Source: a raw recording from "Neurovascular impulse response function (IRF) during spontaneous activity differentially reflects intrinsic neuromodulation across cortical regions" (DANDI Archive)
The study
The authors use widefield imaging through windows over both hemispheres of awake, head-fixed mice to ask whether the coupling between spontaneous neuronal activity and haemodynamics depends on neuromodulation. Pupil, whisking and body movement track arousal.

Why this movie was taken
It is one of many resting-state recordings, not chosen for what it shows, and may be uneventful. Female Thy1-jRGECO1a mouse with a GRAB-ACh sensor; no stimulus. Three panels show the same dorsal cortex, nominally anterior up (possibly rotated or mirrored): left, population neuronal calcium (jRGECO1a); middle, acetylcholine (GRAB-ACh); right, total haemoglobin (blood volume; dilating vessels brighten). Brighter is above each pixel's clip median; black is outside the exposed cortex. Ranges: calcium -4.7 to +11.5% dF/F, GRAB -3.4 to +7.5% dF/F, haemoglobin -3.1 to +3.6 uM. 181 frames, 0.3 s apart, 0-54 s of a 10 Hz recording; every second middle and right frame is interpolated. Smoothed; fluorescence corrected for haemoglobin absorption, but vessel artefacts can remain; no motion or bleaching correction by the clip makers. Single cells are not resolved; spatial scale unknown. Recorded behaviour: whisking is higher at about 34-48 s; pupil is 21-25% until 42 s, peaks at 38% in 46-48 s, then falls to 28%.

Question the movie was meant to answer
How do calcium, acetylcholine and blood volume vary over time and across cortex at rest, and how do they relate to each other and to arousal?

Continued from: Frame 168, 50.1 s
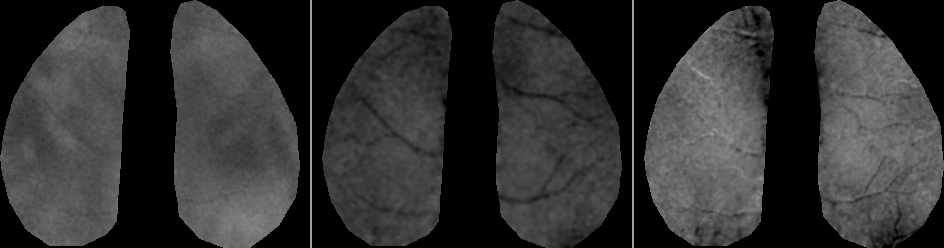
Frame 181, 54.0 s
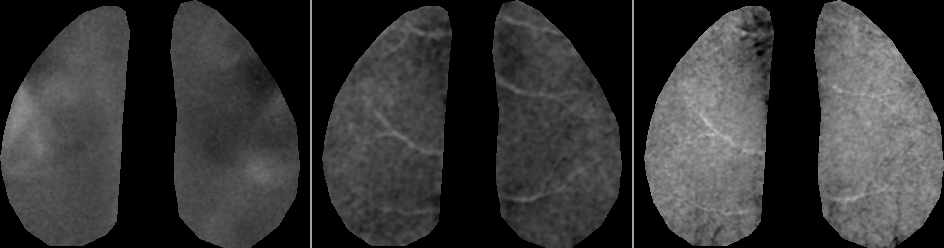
Excitatory networks return to alternating between central bursts and lateral activity as the recorded pupil shrinks, so these switches do not need sustained high arousal. Medial and central cortex fires bilaterally at 50.7 s and again at 52.8 s, strongest in the right core on the second. Each burst gives way within about 0.6 s to weaker lateral patches, and by 54.0 s left lateral and right posterolateral foci are active.

Blood fills tissue and anterior and right lateral branches by 51.3 s and peaks at 51.6 s, with midline vessels still bright at 52.2 s. The delay of about a second suits dilation after the first burst, but there is no distinct new rise over the core, and arteriole and vein timing cannot be separated. At 52.8 s blood abruptly leaves both medial margins and the left midline vessel, then largely returns by 53.4 s, except in left anteromedial cortex. As at 1.8, 14.4 and 42.0 s, this coincides with central activation, so a small movement may displace or compress veins and drive neurons together.

GRAB-ACh brightens briefly in right anteromedial cortex at 51.0 s, beside strong vessel edges, and again modestly on the right during the 52.8 s blood loss, so haemoglobin or motion error probably contributes. By 54.0 s it is slightly below its median in both hemispheres, no longer higher frontally, as expected once frontal cholinergic release has waned.

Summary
In this cortex, excitatory neurons fire in shared bursts, cholinergic axons set a slower tone, and arterioles and veins redistribute blood. From 0 to 33 s, with a small pupil, calcium alternated within a second between lateral patches, central bursts (1.8, 22.5, 25.8, 29.7 s) and wide silence (26.7, 30.9 s). Blood volume swung mostly as a whole, sometimes refilling within 0.6 s (15.0 s). At 34.2 s, as recorded whisking increased, GRAB-ACh rose most in anteromedial cortex, then waned, reaching its median posteriorly by about 39 s. Calcium was subdued at 36-41.7 s. From 42.0 to about 47.5 s, with body movement highest and the pupil dilating, both central cortices stayed strongly active, most at 43.8 s, and GRAB-ACh rose a second time across the whole cortex, peaking at 45.0 s. Blood peaked over both central cores at 45.0 s, and midline vessels refilled from about 45.6 s, probably arterioles then veins. GRAB-ACh fell steeply from 47.4 s as whisking ended and the pupil shrank, while brief bursts continued to 52.8 s.

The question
The movie answers partly. Calcium changes fastest at rest and is patchy, often bilateral. GRAB-ACh is broader and follows whisking and pupil best, in two steps: a mainly frontal rise at whisking onset, then a global rise with body movement and pupil dilation. Blood volume is the most global. It follows calcium by about 0.9-1.2 s, weakly at rest (r about 0.3), and locally on both sides at 43-48 s, when each core stood about 1.2-1.4 uM above its surroundings. Brief right core bursts (22.5, 25.8, 29.7 s) gave no such focus, so a visible local response may need sustained activity or arousal. At rest blood also tends to be low at the moment central cortex fires (r about -0.3), so delayed coupling is not the only influence. One arousal episode cannot show that acetylcholine causes any of this. Vessel patterns shared by GRAB-ACh and haemoglobin throughout, and a GRAB-ACh peak coinciding with the blood peak, limit the cholinergic reading.

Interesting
1. The right central core repeatedly bursts and collapses within about 0.3-0.6 s (22.5, 25.8, 48.3 s), usually with a weaker left partner, but stays active for over five seconds during movement. It may be a locally excitable sensorimotor circuit, or be driven by limb movement. The recurrence is clear, the cause uncertain; some falls outpace the indicator's reported half-decay of about 0.39 s (PMC4846379), so artefact may sharpen them. Test with limb video, sensory mapping, electrophysiology and silencing of either side.

2. Medial margins and the left midline vessel, probably a vein, lose blood exactly when central cortex activates (1.8, 11.4, 14.4, 42.0, 52.8 s), usually recovering within 0.6 s, and stay depleted at 43.2-44.4 s while arteriole-like branches fill. Movement may displace or compress veins while driving neurons; breathing sampled only every 0.6 s could also alias into such swings. Confidence is good for the coincidence, low for the cause. Test with motion tracking, faster sampling, a respiration record, a non-functional fluorophore and two-photon vessel diameters.

3. Acetylcholine rises first in frontal cortex, before the pupil dilates, then everywhere about eight seconds later, suggesting regionally organised release tied to whisking and then to stronger movement. Elsewhere cortical acetylcholine follows facial movement and leads the pupil (PMC13251989). Confidence is moderate for the timing and low for the pattern, given the vessel borders at 36.0, 40.2 and 42.0 s. Test with a ligand-insensitive GRAB mutant, imaging of basal forebrain axons and many whisking onsets.

